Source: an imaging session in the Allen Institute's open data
# Most inhibitory cells at the top of visual cortex are more active when there is nothing to see

The mouse in this session was supposed to lick for water whenever a flashing picture changed. It answered one change out of 349, and it hardly ran. Its visual cortex was therefore observed for an hour almost free of the rewards and locomotion that usually accompany this task.

In that state, most of the inhibitory neurons near the cortical surface did the opposite of what one expects from visual cells. Their activity sank when pictures were shown and climbed whenever the screen stayed blank. When a picture was skipped, 70% of all recorded cells ramped up, including most cells in layer 1. Such a ramp looks like a signal of broken expectation. Here it seems mainly to be a recovery, as cells held down by vision return to their blank-screen level.

## The circuit and the experiment

Cortical inhibition comes from several families of neurons. Parvalbumin cells inhibit the cell bodies of excitatory neurons, and somatostatin cells inhibit their dendrites. VIP cells mainly inhibit somatostatin cells, which inhibit them in return. Layer 1, the outermost tenth of a millimetre, has its own interneurons, many marked by the gene NDNF. They sit among the dendritic tufts where feedback from other brain areas arrives.

In this five-month-old female mouse, inhibitory neurons of all families carried the calcium indicator jGCaMP8s, but no cell's family is known. Eight planes in primary visual cortex, each 400 µm across and between 34 and 286 µm deep, were imaged 9.5 times a second. The focus drifted by 8 to 13 µm over the session. The planes yielded 549 cells, leaving out those that had unstable baselines or might have appeared twice. Activity is given as ΔF/F, the fractional rise in fluorescence above a cell's baseline.

The session opened with five minutes of blank grey screen. For the next hour, one of eight natural pictures flashed for a quarter of a second every 0.75 seconds. A picture typically ran for about 12 flashes before another replaced it, and about 4% of flashes were skipped. Five more blank minutes and five minutes of a repeating film closed the session.

The pictures were the second set used in the animal's training programme, at a stage when they would normally have been seen on at least one earlier day. Only five licks were registered, none at the five free drops of water in the first minute of pictures. The mouse may have been disengaged, or the lick sensor faulty. The wheel turned faster than 5 cm/s for about 1% of the hour.

## What the cells did

### 1. A missing picture raises activity in most inhibitory cells, especially near the surface

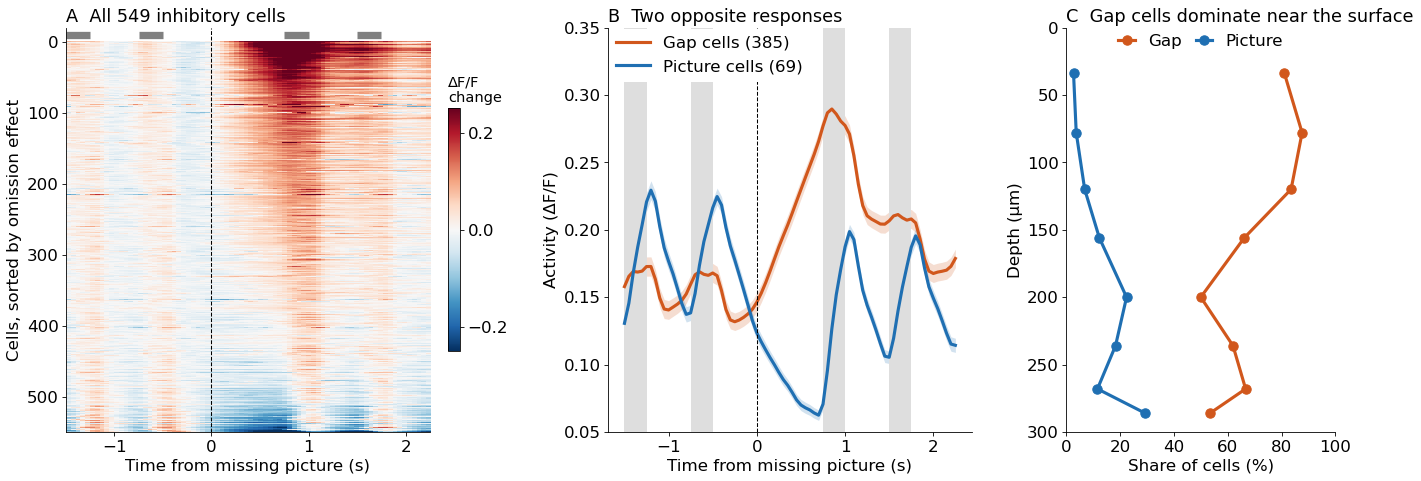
*Activity around a skipped flash. Grey bars mark pictures, and the dashed line marks when the missing one was due.*

Across 198 omissions, 385 cells (70%) rose more than they did over an ordinary flash cycle. I will call them gap cells. Their mean activity climbed from 0.13 to 0.29 ΔF/F and turned down only after the next picture appeared. As a group they rose on 94% of omissions.

Another 69 cells (13%) fell. Nearly all of these responded to ordinary flashes and simply faded without one, so I will call them picture cells. The two names describe the ends of a continuum, but a cell's place on it was very stable: alternate omissions gave almost the same values (correlation 0.96).

The balance shifted with depth. Between 34 and 120 µm, 84% of cells were gap cells and 4% were picture cells. Between 200 and 286 µm, the shares were 59% and 20%. The omission effect, meaning the extra rise compared with an ordinary cycle, averaged 0.11 ΔF/F across all upper cells and 0.04 across the lower ones. Even in the top plane, well inside layer 1, 60 of 74 cells ramped.

Movement did not cause the ramp, which was just as large on the 89 omissions when the wheel was nearly still. Stray light from the surrounding mesh of axons and dendrites matters more, because that mesh ramped too and is only partly removed from these values. Subtracting it in full left 57% of cells ramping, and a deliberately excessive correction left 44%. The depth gradient survived both.

Omission ramps are known from VIP cells in mice performing this task with familiar pictures (eLife 2020, PMC7043888). VIP cells are a minority of interneurons, however, and especially of those in layer 1. So high a share suggests that other layer 1 families behave the same way. The gradient probably reflects the changing mix of families, with more parvalbumin and somatostatin cells lower down.

### 2. The ramp looks like a return to the blank-screen level

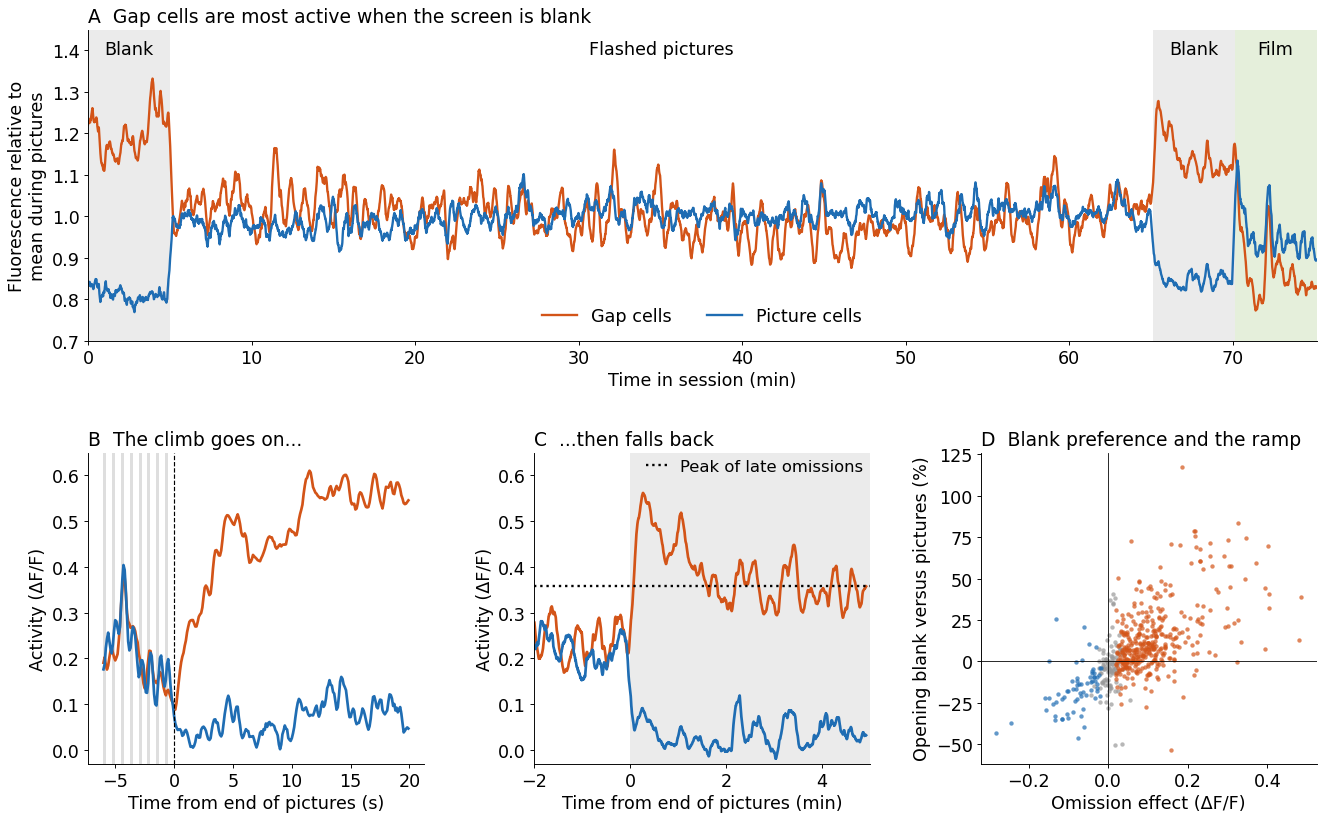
*The two groups across the session (A), and over the seconds (B) and minutes (C) after the pictures ended. Each dot in D is one cell.*

A cell that signals a violated prediction should react only after the violation. Gap cells began to turn upward about a quarter of a second before each picture was due, whether or not it came. When it did not, they rose steadily at 0.17 to 0.18 ΔF/F per second, with no separate burst.

The end of the hour provided one omission that never ended. Gap cells went from 0.09 ΔF/F to 0.28 after 1.5 seconds, 0.48 after five and 0.55 after twelve. This was an overshoot, perhaps a rebound or a rise in arousal, and it faded within two minutes. Four minutes in, they were at 0.33, against 0.21 during the last five minutes of pictures. Ordinary omissions late in the hour peaked at 0.36, so one skipped flash was enough to reach the settled blank-screen level.

The strongest evidence comes from the opening blank screen, before any picture had been shown that day. Then, 78% of gap cells were brighter than during the first five minutes of pictures, by a median of 10% across the group. Picture cells were about 17% dimmer. Across all cells, this preference for the blank screen predicted the omission effect with a rank correlation of 0.66, and the relation held within every plane. The closing blank screen gave nearly the same result (0.63), so slow fading or drift cannot explain it.

The film, which has no blank intervals, pushed gap cells lowest of all. After a brief burst at its start, 96% of them averaged below their preceding blank-screen level, with a median drop of 20%.

The likely mechanism is inhibition of inhibition. VIP cells in visual cortex are suppressed by high-contrast patterns, which somatostatin cells prefer (eLife 2020, PMC7591255). In auditory cortex, strong sounds suppress layer 1 NDNF cells, and silencing the output of somatostatin cells removes that suppression (Neuron 2018, PMC6226614). Each flash may therefore renew an inhibition that wears off in the gaps. Electrical recordings in this task likewise found that firing in visual cortex ramps straight through the time of an omitted picture (Science Advances 2025, PMC12094227).

Because the rhythm never varied, the ramp could still include anticipation of the next flash. The first ten omissions, all within three minutes of the first picture, produced a rise of only 0.04 ΔF/F, against 0.12 afterwards. The circuit may have needed those minutes to pick up the rhythm. Alternatively, the fresh pictures or the free water may have altered its state.

### 3. Each picture sets its own level of activity

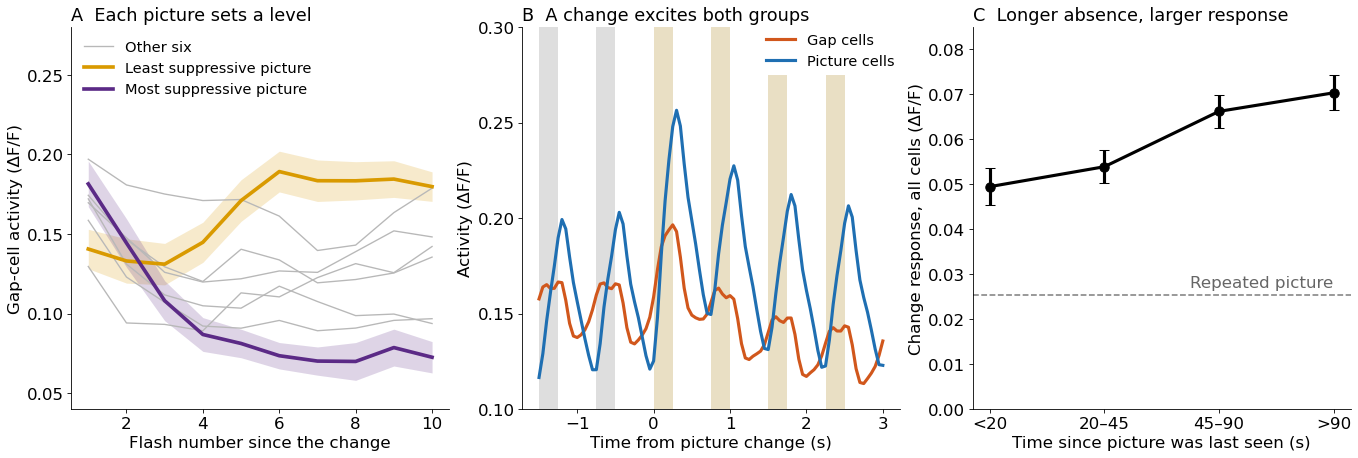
*Gap-cell activity through a run of one picture (A), responses to a change (B, new picture in tan), and their dependence on how long the picture had been absent (C).*

The pictures did not suppress gap cells equally. Over the first four to six flashes of a run, the group moved from the level left by the previous picture to one characteristic of the new picture. The levels ranged from 0.08 to 0.19 ΔF/F, a spread as large as the omission effect itself. They recurred in the two halves of the hour (correlation 0.83), persisted when the mouse was still, and explained 22% of the variation between runs.

The cells partly agreed about the pictures. More than half of gap cells were lowest for the same picture, although shared fluctuations alone would give about 35%. Of the repeatable differences between pictures, 38% were common to the group, or 27% after full subtraction of surrounding light. The rest varied from cell to cell.

The shared part suggests a common source that pools over a wide area, perhaps tracking contrast or texture. That is a guess, since the pictures themselves were not available for inspection. Whether picture cells supply the suppression remains open. The pictures that most suppressed gap cells were not reliably those that most activated picture cells (correlation between their levels 0.27, not significant). But there were only eight pictures, and the sign reversed when surrounding light was fully subtracted. A picture-dependent change in pupil size or arousal is also possible.

### 4. A changed picture evokes a larger response, more so after a long absence

Although almost no changes drew a recorded lick, the interneurons registered them. The mean response to the first flash of a new picture was 0.063 ΔF/F, against 0.025 for the repeat just before it. The increase was significant in 401 cells (73%), and no cell showed a significant decrease. The surrounding mesh shared much of this signal, however, and subtracting its light in full left 32% of cells with a significant increase.

Picture cells went from 0.063 to 0.117, and were back to their usual response size by the second flash. Gap cells went from 0.017 to 0.049, but only 26% of them kept a significant increase after full subtraction. Unlike the ramp, their average increase vanished under the excessive correction. A new picture therefore seems to excite some gap cells briefly, before suppression wins over the following seconds.

The response also depended on events much further back. A picture returning within 20 seconds evoked 0.050 ΔF/F, while one absent for more than 90 seconds evoked 0.070, about 40% more. These values allow for which pictures were involved, the length of the preceding run, prior activity and movement. The effect was modest on single changes (correlation 0.24 over 346 changes), but appeared equally in both halves of the hour and in both groups, and survived full subtraction. It was absent from the flash preceding the change.

The probable cause is picture-specific adaptation in the excitatory cells or synapses that drive these interneurons. One component sets in after a single flash. Another takes a minute or so to recover, and survives the showing of several other pictures in between.

The identity of the preceding picture also lingered. It could be read from the population on 72% of changes more than two seconds into the new run, and on 37% after five seconds (chance 14%). Much of this may be leftover calcium, however. The fresh rise evoked by each flash identified the preceding picture on only 19% of changes by the second flash.

### 5. Small movements lift both groups together

The mouse seldom ran, but it often nudged the wheel. Around 244 such movements that followed a still period, about 95% of cells became more active, or 78% after full subtraction of surrounding light. Gap cells rose by 0.08 ΔF/F and picture cells by 0.10. A fidget thus did about as much to a gap cell as two-thirds of an omission. Activity peaked within half a second and remained partly raised three seconds later, as did wheel movement.

A cell's response to movement was almost unrelated to its response to omission (rank correlation 0.05). And although a blank screen drove the two groups apart, their fluctuations between runs of the same picture went together (correlation 0.64, though only 0.25 after full subtraction).

The population therefore seems to have at least two separate controls. Vision shifts the balance between the groups, while something tied to movement raises both. Arousal-related input, such as acetylcholine, is a plausible source. Locomotion is known to activate VIP, somatostatin and parvalbumin cells alike during visual stimulation (eLife 2016, PMC5030095). Eye movements accompanying the fidgets could contribute too. Displacement of the brain alone is unlikely, because it should dim many cells as well as brighten others.

### 6. A few cells report a gap, but many are needed to name the picture

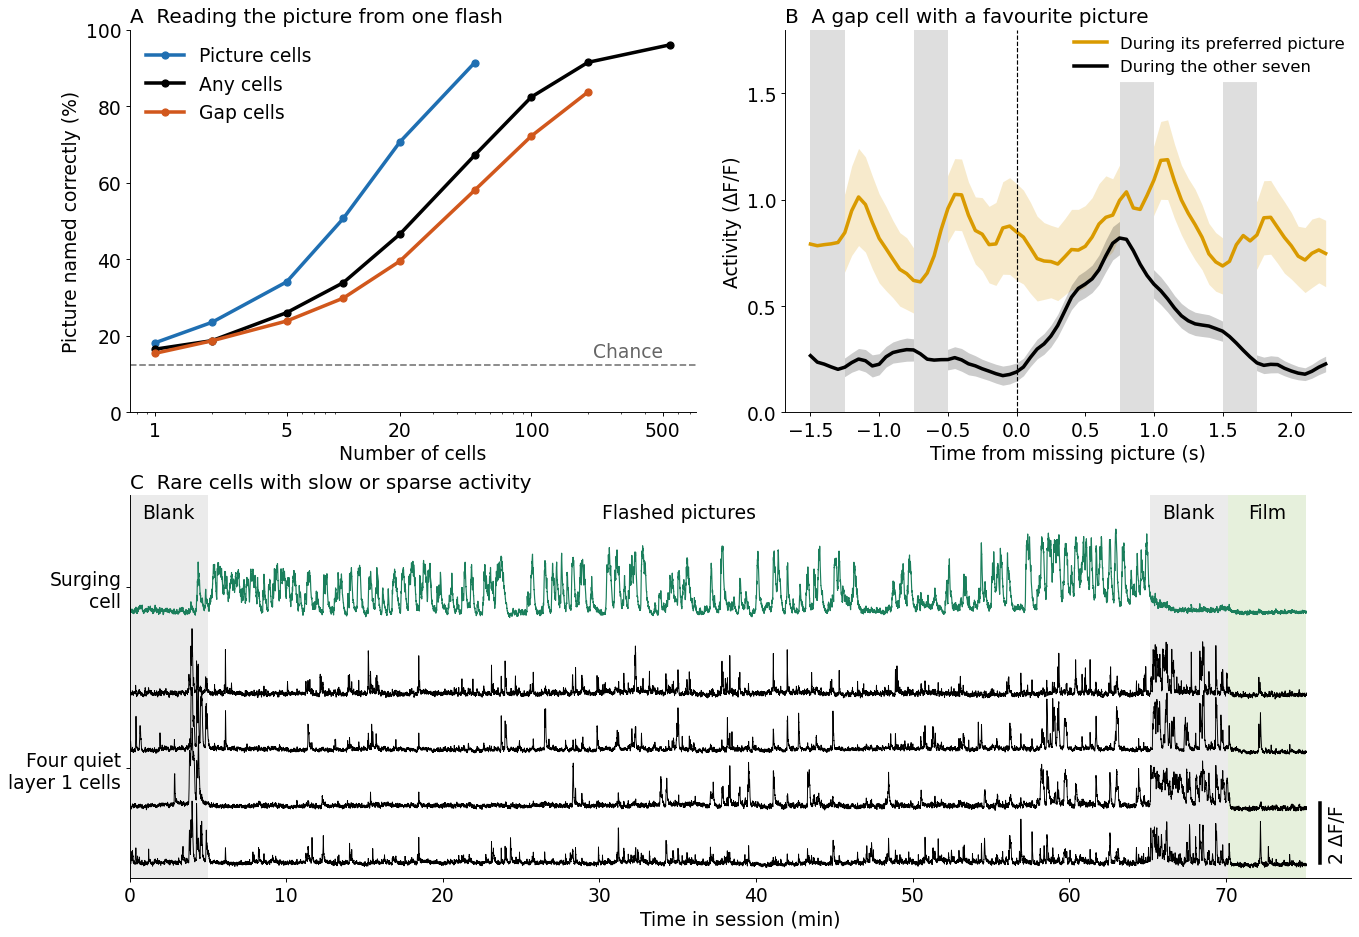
*Accuracy of picture identification as cells are added (A), and some unusual cells (B, C).*

Because so many cells share the ramp, it is easy to detect. Tested on held-out stretches of the session, a weighted sum of ten random cells told an omission from an ordinary flash with 83% accuracy, and fifty cells reached 94% (chance 50%). Changes were harder to detect: fifty cells gave 74%, and the whole population 88%.

Inhibitory cells are often described as broadly tuned, yet together they identified which of the eight pictures was on the screen on 96% of flashes (chance 12.5%). That includes activity carried over from earlier repeats; each flash's fresh rise alone gave about 75%. With the carry-over, ten random cells managed 34%, fifty 67% and two hundred 91%. Fifty picture cells did as well as those two hundred, whereas fifty gap cells reached only 58%. Fifty cells from the lower planes scored 75%, against 57% for the upper planes.

Some of the advantage of picture cells follows from their being defined by a visual response. It also fits the known tendency of parvalbumin and somatostatin cells to pool nearby excitatory neurons and inherit their biases. Gap cells each say less about the picture, but two hundred of them still reached 83%.

### 7. A few cells stand out

One cell at 78 µm produced huge, slow surges, typically 1.4 ΔF/F high, 11 seconds long and half a minute apart. It made 100 during the hour of flashes, two late in the opening blank period, and none during the closing blank period or the film. The surges were far larger than anything in the surrounding tissue and barely followed the wheel. They did depend on the picture: 29 began during the one that least suppressed gap cells, and only three during the one that most suppressed them. They may be a very slow visual response that builds over repeated flashes.

Four cells in the top plane were nearly silent during the pictures, exceeding 0.5 ΔF/F only 2 to 4% of the time. On the closing blank screen they did so 21 to 67% of the time. They were especially bursty examples among 45 gap cells with a similar contrast, 13 of them in that plane. Although typically 230 µm apart, the four tended to burst together, with correlations of 0.46 against 0.23 among other cells of the plane. They may be high-threshold cells that respond to a shared input mainly when visual suppression lifts.

One gap cell at 200 µm was also sharply selective. It sat near 1.0 ΔF/F during one picture and at 0.1 to 0.2 during the other seven. Omissions of those seven raised it by 0.53, but omissions of its favourite added almost nothing. It was also highly active during the film. Its suppression appears to depend on what is shown, which warns against treating all gap cells as detectors of blankness.

## What this suggests about the circuit

In this one mouse, the onset of pictures redistributed activity among inhibitory cells. A deeper minority followed each flash, responded more to a change and carried precise information about the picture. A large, mostly superficial majority was held at a level set partly by the picture, and rose again as soon as vision paused. Both the ramps and the change responses occurred with almost no reward or recorded licking.

If gap cells are mostly VIP and layer 1 cells, a pause in vision would alter which cells control the dendrites of excitatory neurons, and so how feedback reaches them. That remains a hypothesis, because excitatory cells were not recorded. Molecular identification of these neurons would test the proposed families. Flashing pictures at irregular intervals would show how much of the ramp, if any, needs an expectation.

